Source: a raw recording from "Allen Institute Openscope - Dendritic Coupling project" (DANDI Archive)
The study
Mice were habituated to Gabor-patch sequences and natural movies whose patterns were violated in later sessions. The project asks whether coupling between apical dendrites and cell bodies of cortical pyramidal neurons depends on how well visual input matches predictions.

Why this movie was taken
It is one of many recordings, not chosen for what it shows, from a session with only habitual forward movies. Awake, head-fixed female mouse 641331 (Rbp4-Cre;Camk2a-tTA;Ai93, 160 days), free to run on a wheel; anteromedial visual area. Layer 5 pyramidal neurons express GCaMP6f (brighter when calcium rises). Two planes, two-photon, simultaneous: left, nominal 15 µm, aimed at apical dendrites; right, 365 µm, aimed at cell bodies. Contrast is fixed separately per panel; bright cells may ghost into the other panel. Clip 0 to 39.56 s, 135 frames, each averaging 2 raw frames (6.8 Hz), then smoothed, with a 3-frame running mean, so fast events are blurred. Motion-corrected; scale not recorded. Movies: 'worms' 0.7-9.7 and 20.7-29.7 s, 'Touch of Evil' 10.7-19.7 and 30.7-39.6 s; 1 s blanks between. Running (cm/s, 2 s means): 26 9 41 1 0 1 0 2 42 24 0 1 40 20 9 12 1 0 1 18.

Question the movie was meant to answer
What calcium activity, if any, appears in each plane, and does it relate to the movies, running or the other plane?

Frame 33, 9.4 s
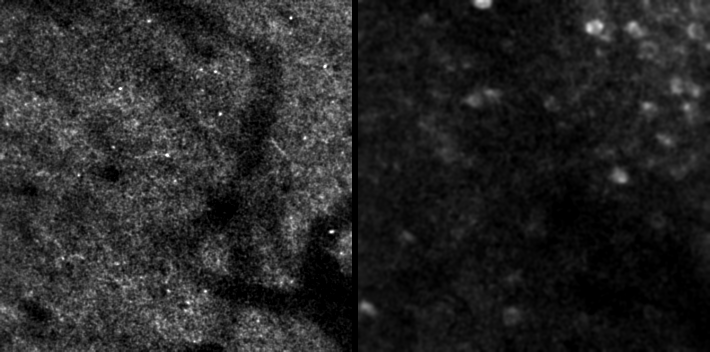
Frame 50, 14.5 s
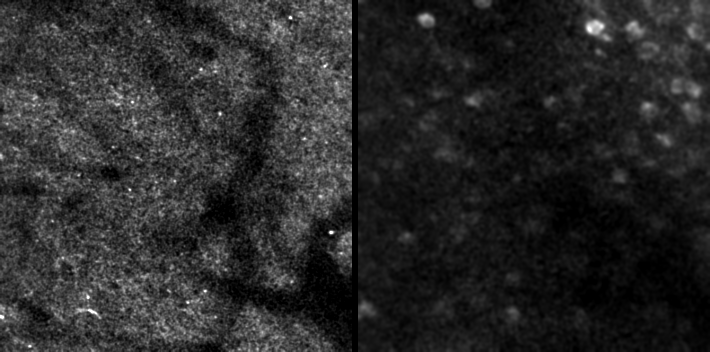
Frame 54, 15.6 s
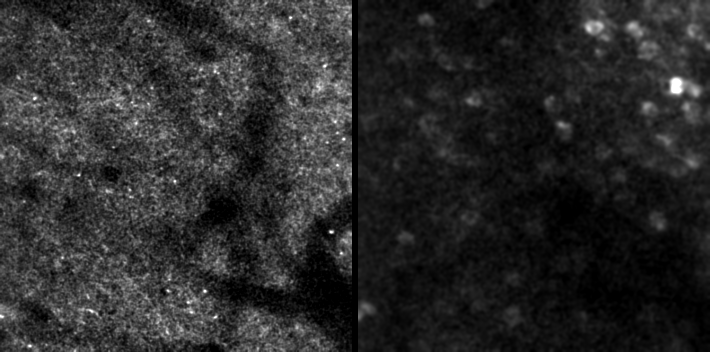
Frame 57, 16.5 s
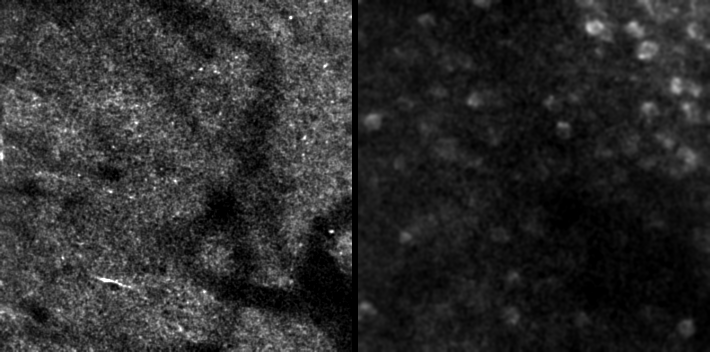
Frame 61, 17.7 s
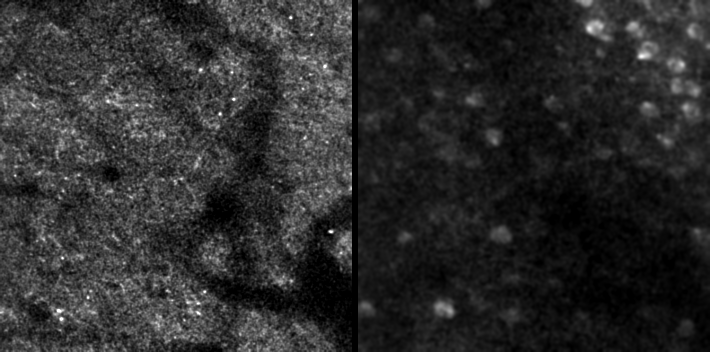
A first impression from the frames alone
Tuft segments accompany this neuron's unscheduled events but not its film-locked ones. Frames: the isolated soma rises at about 9.4, 13.3-14.5, 33.4-34.2 and 38.1-38.7 s. The 13-14 and 33-34 s events fall at the same point of 'Touch of Evil', weak then strong, and no matching segments light at the strong one. The 9.4 and 38.1 s events do not recur in the other showing of their film (no rise near 29.5 or 18 s), and thin segments beside the dark band appear with both. The 33.7 s soma is about as bright as at 9.4 s, so somatic size alone does not explain the missing segments. Inference: if soma and segments are one neuron, the tuft may join when activity is internally driven or unscheduled and stay out when a familiar film drives the cell. That is close to the prediction-dependent coupling the project asks about. Only four events, and shared identity is unproven.

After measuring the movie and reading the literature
A film-timed neuron fired without its likely dendrites
One deep neuron in a mouse's visual cortex became active at the same moment of a familiar film in 3 of 3 ordinary forward showings on two recording days; on the first day, surface branches that may belong to it stayed dark at both of those moments but lit during 2 other bursts, one of them no larger.

Three limits come first. No trunk links the deep cell body to the surface segments. The tuft cannot be tested in the second recording of this film, because that superficial plane does not match. And only one film-timed event is large enough to compare.

Layer 5 neurons send a dendrite to the cortical surface, where its tuft receives feedback input. Does a burst at the cell body always engage the tuft? Here one isolated deep cell body has four main events and a small fifth. Thin surface segments light at 2 of the 4, near 9.4 and 38.1 s, and nowhere else in the clip. The two segments picked by eye show this without the third, which was found by correlation with the soma. 

The comparison that matters is 9 s against 33 s: somatic rises of 90 and 94, with segment signal at the first and none at the second. The 33 s event is the larger under all 12 deblurring settings, and neither is clipped. Motion, focus and crosstalk do not account for it. The three-frame averaging spreads an event by one frame, so it could not remove a tuft signal that is clear at 9 s; but it and the 0.3 s sampling hide spike patterns that may decide recruitment. The 40 s excerpt is what makes the counts so small.

Shared identity is likely but less secure than it first looks. This soma is the best match of 105 and the only one of 48 active somata to fit both segment onsets. Yet two random onsets find a match among those 48 in 27% of draws. I put it at about 65%.

The film-timing of the soma is better supported. Six days later the matched cell's largest event comes 2.92 s into the forward film, beside 2.88 and 2.96 s before: 3 of 3 forward showings. It has two smaller rises elsewhere in that clip, and none at 2.9 s when the film started reversed. This soma's own two-showing correlation did not beat its shift null, because of the unscheduled 38 s event. The two unscheduled events did not recur at their film moments.

That familiar film drive keeps the tuft out remains untested: 0 of 2 against 2 of 2, which matches the labels by chance one time in six, and the weak 14 s event may simply be too small. Francioni 2019 already reports that about 40% of layer 5 somatic events miss the tuft, some large ones included, without an effect of visual stimulation. What is left as new is one cell in which the misses are the film-timed events. Counting over the full session would settle it.

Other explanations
1) Segments belong to another neuron (about 35%). Raised because of the 27% chance match. Soma (317,87) is active in both windows but starts one to two frames late at 9 s and has large events at 15.9, 20.4 and 33.7 s without S1-S3, so not that one; a cell outside the deep plane remains possible.
2) Size threshold: can explain the weak 14 s event; against it, 33 s equals or exceeds 9 s. Spike frequency within a 0.3 s frame is unseen, so a burst-frequency threshold, as proposed in PMC6974354, stays open.
3) Defocus or shift at 33 s (about 3%): no sign.
4) Film-timing by coincidence (about 5%): third showing within 0.1 s of the phase of the other two; active somata as a group repeat between the two main showings (mean r 0.29, shift null maximum 0.08).
5) Running: 9.4 and 33 s both fall in still 2 s bins, 38 s near a run onset; it does not separate tuft from no tuft.
6) Film or prediction gating of the tuft (about 12%).

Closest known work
Nearest: PMC6974354 (opened; Francioni 2019). Same: layer 5 soma, trunk and tuft in awake mouse visual cortex; about 40% of somatic events fail to reach the tuft; it explicitly notes relatively large somatic transients missing distally. Different: V1, identified neurons, mostly small events lost, coupling unaffected by visual stimulation or locomotion. Left as new: one AM example, with unproven identity, where the missing-tuft events are those timed to a repeated film moment; I saw no such comparison in the passages read.
PMC10860604 (opened in part): pattern violation; somata and dendrites from different neurons.
PMC13537764 (opened in part): frontal layer 5 tufts and somata encode different signals; discusses somatic firing uncoupled from the tuft; no film.
PMC10192216, PMC7001879, PMC11677229, PMC13612898: openings only, not opened.

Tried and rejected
Crosstalk as the segment source: rejected. Defocus or shift: no sign. Clipping hiding a size difference: none at 9 or 33 s. Deblurring choice: 33 s exceeds 9 s under all 12 settings. Alternative branches at 33 s: none identified; one 36-px patch shared with 38 s at z>3 not resolved. Soma (317,87) as owner: timing argues against. Generalising to other somata: few events, null clusters often as large, circular selection; no claim made. Identity by chance onset match: came out weak, 27%. Tuft in rec_15984290: plane does not match. Shift null for this soma's own two-showing correlation (r 0.30) failed to support film-timing, since other shifts give up to 0.68, driven by the unscheduled 38 s event.

